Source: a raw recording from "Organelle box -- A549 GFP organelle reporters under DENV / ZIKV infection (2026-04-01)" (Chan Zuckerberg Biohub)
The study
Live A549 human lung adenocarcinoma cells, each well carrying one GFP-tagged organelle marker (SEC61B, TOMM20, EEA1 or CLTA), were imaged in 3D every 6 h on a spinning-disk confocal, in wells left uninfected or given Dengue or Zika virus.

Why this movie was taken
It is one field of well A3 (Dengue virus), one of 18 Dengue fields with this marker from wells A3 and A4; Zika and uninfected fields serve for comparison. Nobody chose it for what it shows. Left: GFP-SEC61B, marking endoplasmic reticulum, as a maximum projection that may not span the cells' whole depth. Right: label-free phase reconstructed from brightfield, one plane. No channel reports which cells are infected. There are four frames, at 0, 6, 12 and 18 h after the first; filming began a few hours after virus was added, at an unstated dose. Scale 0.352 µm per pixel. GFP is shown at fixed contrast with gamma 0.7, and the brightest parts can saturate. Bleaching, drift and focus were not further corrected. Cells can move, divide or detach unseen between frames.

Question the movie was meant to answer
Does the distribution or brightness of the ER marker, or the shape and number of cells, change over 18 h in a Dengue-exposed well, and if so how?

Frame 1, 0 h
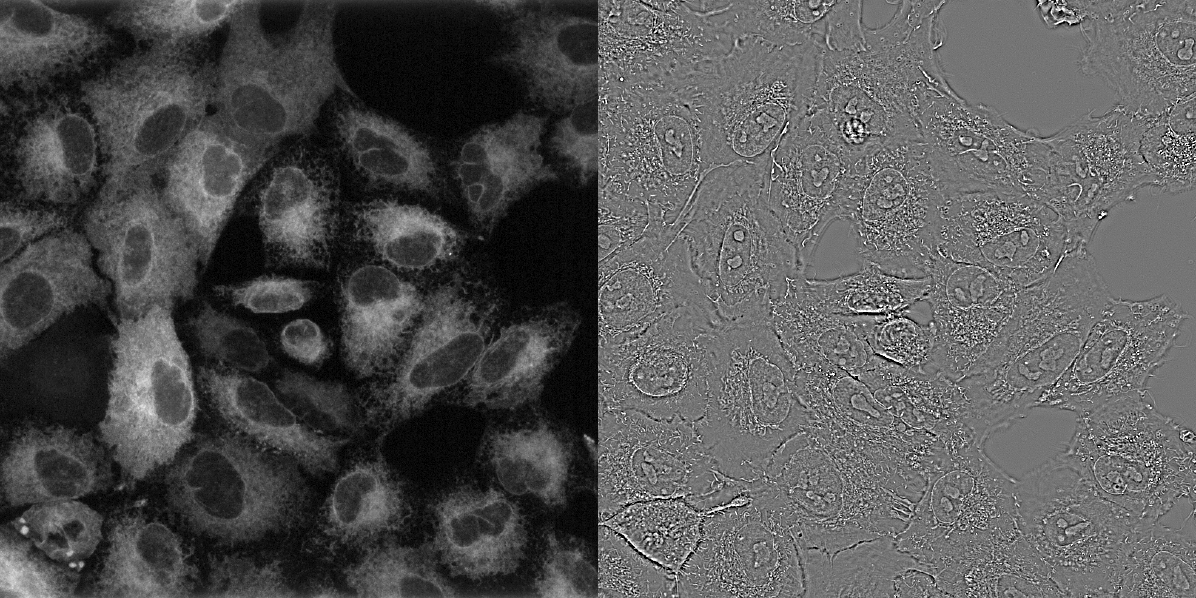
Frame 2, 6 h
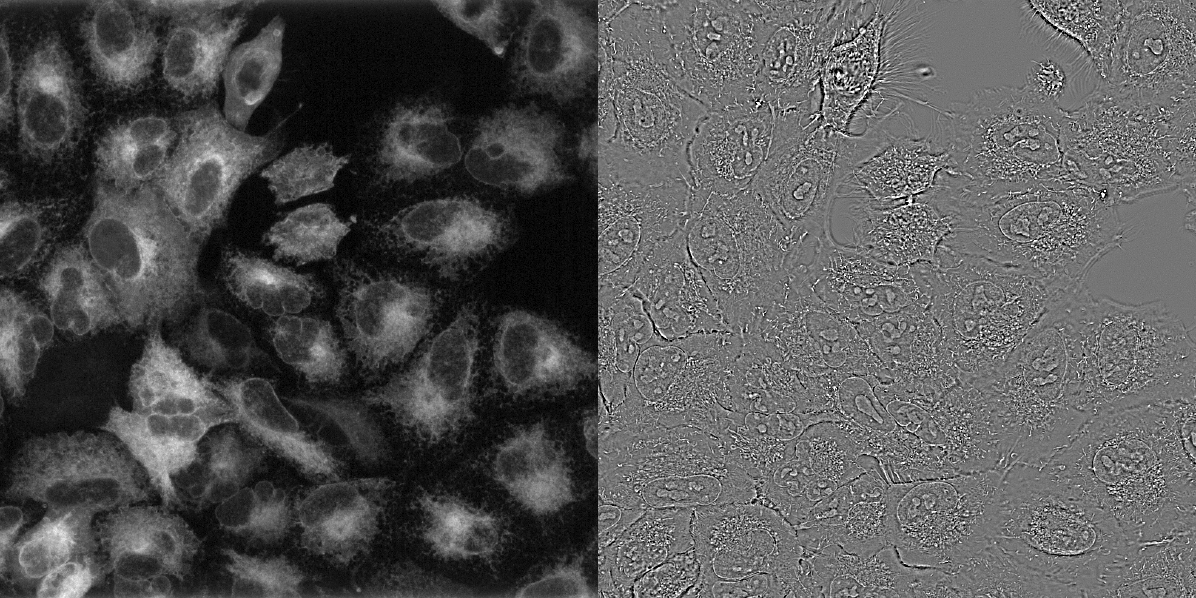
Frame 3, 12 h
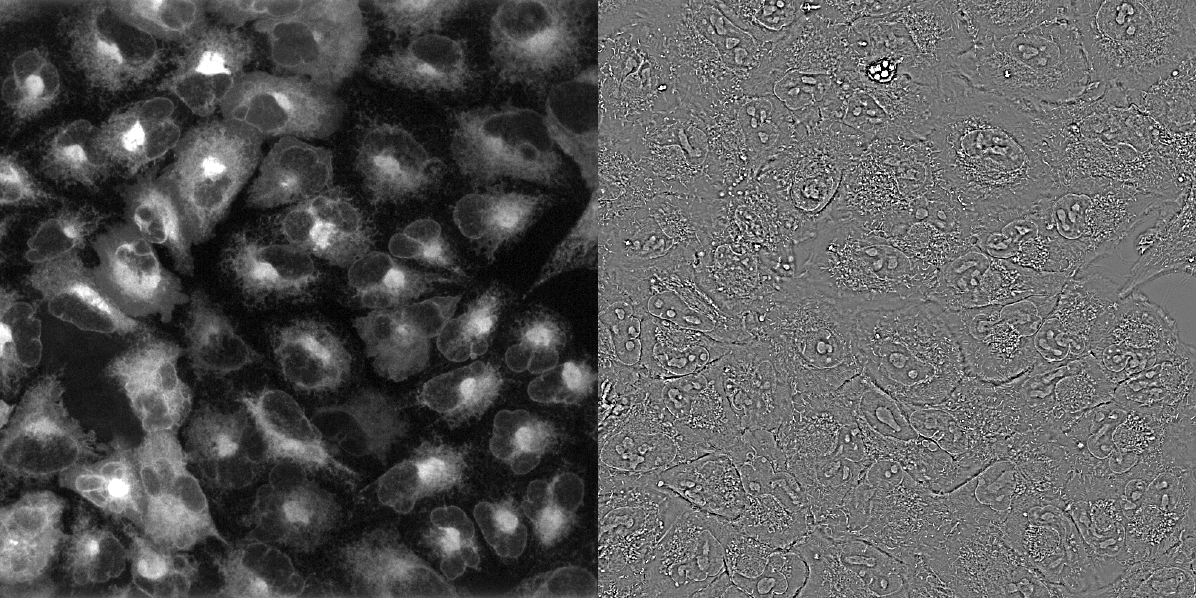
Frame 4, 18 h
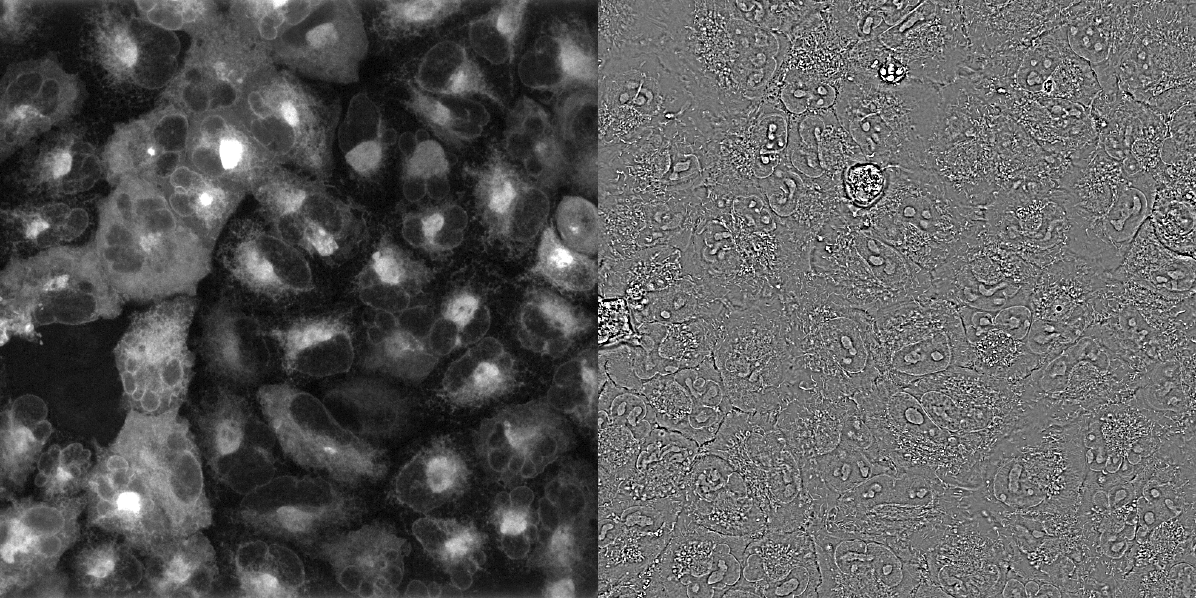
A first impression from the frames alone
One probable lineage goes from a single nucleus to a many-compartment nucleus after division, without an ER mass. Seen: a bright cell with one largely smooth nucleus at 0 h is replaced at 6 h by an equally bright pair whose lobed nuclei face each other in near mirror symmetry. The upper cell's nucleus is a cluster of many SEC61B-rimmed compartments by 18 h, with no compact mass. The mirrored lobes suggest a fault at mitotic exit, and the later increase suggests continued fragmentation or another failed mitosis. Known: ER membrane left among chromosomes can disturb segregation and envelope sealing. Inference: excess ER or marker, or virus-altered ER, may do this here. The lineage is inferred across 6 h gaps.

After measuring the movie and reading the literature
Bright cell divides into daughters with broken-up nuclei
In one dengue-exposed field, one bright cell appears to divide and one daughter ends up with a nucleus in several pieces, but similar nuclei occur in uninfected wells and a masked count found no clear excess with dengue at the time the pair appeared.

Said first: the tests that would prove a faulty mitosis, a DNA or lamin label and frames through the division, cannot be run on this movie, and no channel tells which cells are infected. The one test of a virus effect that could be run with masking came out without a clear effect.

A nucleus loses its envelope at mitosis, and ER membrane rebuilds it around the separated chromosomes. Scattered or membrane-wrapped chromosomes give lobed nuclei or micronuclei (PMC9066052).

Seen, in one probable lineage: at 0 h a bright cell has one slightly scalloped nucleus. At 6 h two equally bright cells lie in its place, their roughly three-lobed nuclei facing each other. By 18 h one of the two has about 5-6 clear SEC61B-rimmed compartments and no compact ER mass; the other has a large oval nucleus and one smaller compartment. Brightness stays at 0.37-0.55 in linearised units, supporting, not proving, kinship.

One part of the first reading fails. The upper cell already has small rimmed compartments at 6 h. The later increase may reflect a turning cell seen in maximum projection, and the sister does not fragment further. Continued fragmentation or a second failed mitosis is not shown. Projection is unlikely to have made the 6 h lobes, which have matching outlines in the phase plane. Nucleolus-like bodies at 12 h suggest that several compartments are nuclear; the smallest may be vacuoles.

The controls narrow the claim. Lobed or multi-compartment nuclei occur in 5 of 5 other movies, including 2 of 2 uninfected. Uninfected A2 has a facing lobed pair at comparable marker level (0.34-0.42), and uninfected A1 a bright, mass-free cell with a cluster of rimmed compartments. The form needs no virus. In DENV1_7 very bright cells keep single oval nuclei while dim ones are lobed, so marker level alone looks insufficient; no correlation was measured.

In a masked count at 6 h, cells with three or more compartments were 14 of 98 in three Dengue fields and 4 of 42 in two uninfected fields (p = 0.59). Rough unblinded counts at 18 h were about 16 of 50 in the main field against 3-4 of 38 and 2 of 32, but by then ER masses and crowding confound the comparison. Automatic segmentation failed its visual check.

Commitment: division with lobed or micronucleated reassembly, about 65%, inferred from one lineage; cause untested. A dengue-specific fault is about 10%. The nearest opened paper, PMC5180086, already shows lagging chromosomes and micronuclei in dividing Zika-infected neural progenitors. What is left is one example in dengue-exposed A549, without a shown link to the virus. No paper accompanies the record.

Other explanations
(a) Dengue-specific mitotic-exit fault: for, the rough unblinded 18 h excess; against, masked 6 h count 14/98 versus 4/42 (p = 0.59), the same form in 2 of 2 uninfected fields, unknown infection of this cell. About 10%.
(b) Excess ER or marker level as the cause: for, an uninfected lobed pair at comparable level (0.34-0.42 linear); against, dim lobed cells and very bright cells with one oval nucleus (at least two in DENV1_7). No level-versus-lobes correlation was measured. About 10%.
(c) Continued interphase fragmentation, or a second failed mitosis: for, more distinct rims at 18 h; against, compartments already at 6 h, sister does not progress, projection effects. About 15%.
(d) Some small compartments are ER-bound vacuoles: untested; about 30% for at least some; less likely for those with nucleolus-like bodies.
(e) Moulding by a compact ER mass: none seen here; under 5%.
(f) Two unrelated bright cells moved in: about 10%.
(g) Saturation, drift or gamma as source of the 6 h lobes: under 5%; projection as source of the apparent later increase: quite possible.
Rivals overlap, so values do not sum to 100.

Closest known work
NEAREST, PMC5180086 (opened in passages): live H2B-mCherry imaging every 10 min of Zika-infected human neural progenitors shows lagging chromosomes, micronuclei and multipolar division, more often than in mock. Same: a flavivirus and abnormal nuclei after division, also present at a lower rate in controls. Differs: Zika not dengue, neural progenitors not A549, DNA not ER marker.
PMC9066052 (opened in passages): GFP-Sec61beta live imaging; ER-ensheathed misaligned chromosomes are missegregated and form micronuclei. Same marker; no virus.
PMC10754076 (opened in passages): flaviviruses gather ER into perinuclear compartments; matches the masses in other cells, not this one.
PMC9640912 (opened in passages): ER reporter in dengue infection; returned passages do not describe lobed nuclei.
PMC7773337 (abstract only): failed membrane removal from mitotic chromatin alters post-mitotic nuclear shape.
Left as new: only a single example in dengue-exposed A549 seen by SEC61B, with no shown link to virus.

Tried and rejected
Automatic basin segmentation over 6 movies: the overlay missed many obvious nuclei and included gaps between cells, so it is not used; its small-compartment fraction rose 0.59 to 0.94 in the main field, but was 0.75-0.83 in uninfected fields at 0 h and fell to 0.65-0.73 at 18 h. 
Masked count at 6 h: tiles shuffled, rotated and contrast-normalised, scored before the key was opened; no significant excess. Masking was imperfect, since I had seen these fields before and recognised the focal pair (which is included in the 5/29); one scorer, whole cells pooled as independent although they cluster by field. Tiles cut cells at quadrant edges.
18 h counts are unblinded and approximate. Phase registration failed. Searches for dengue-linked lobed nuclei or micronuclei gave no direct match; a check gave context only.

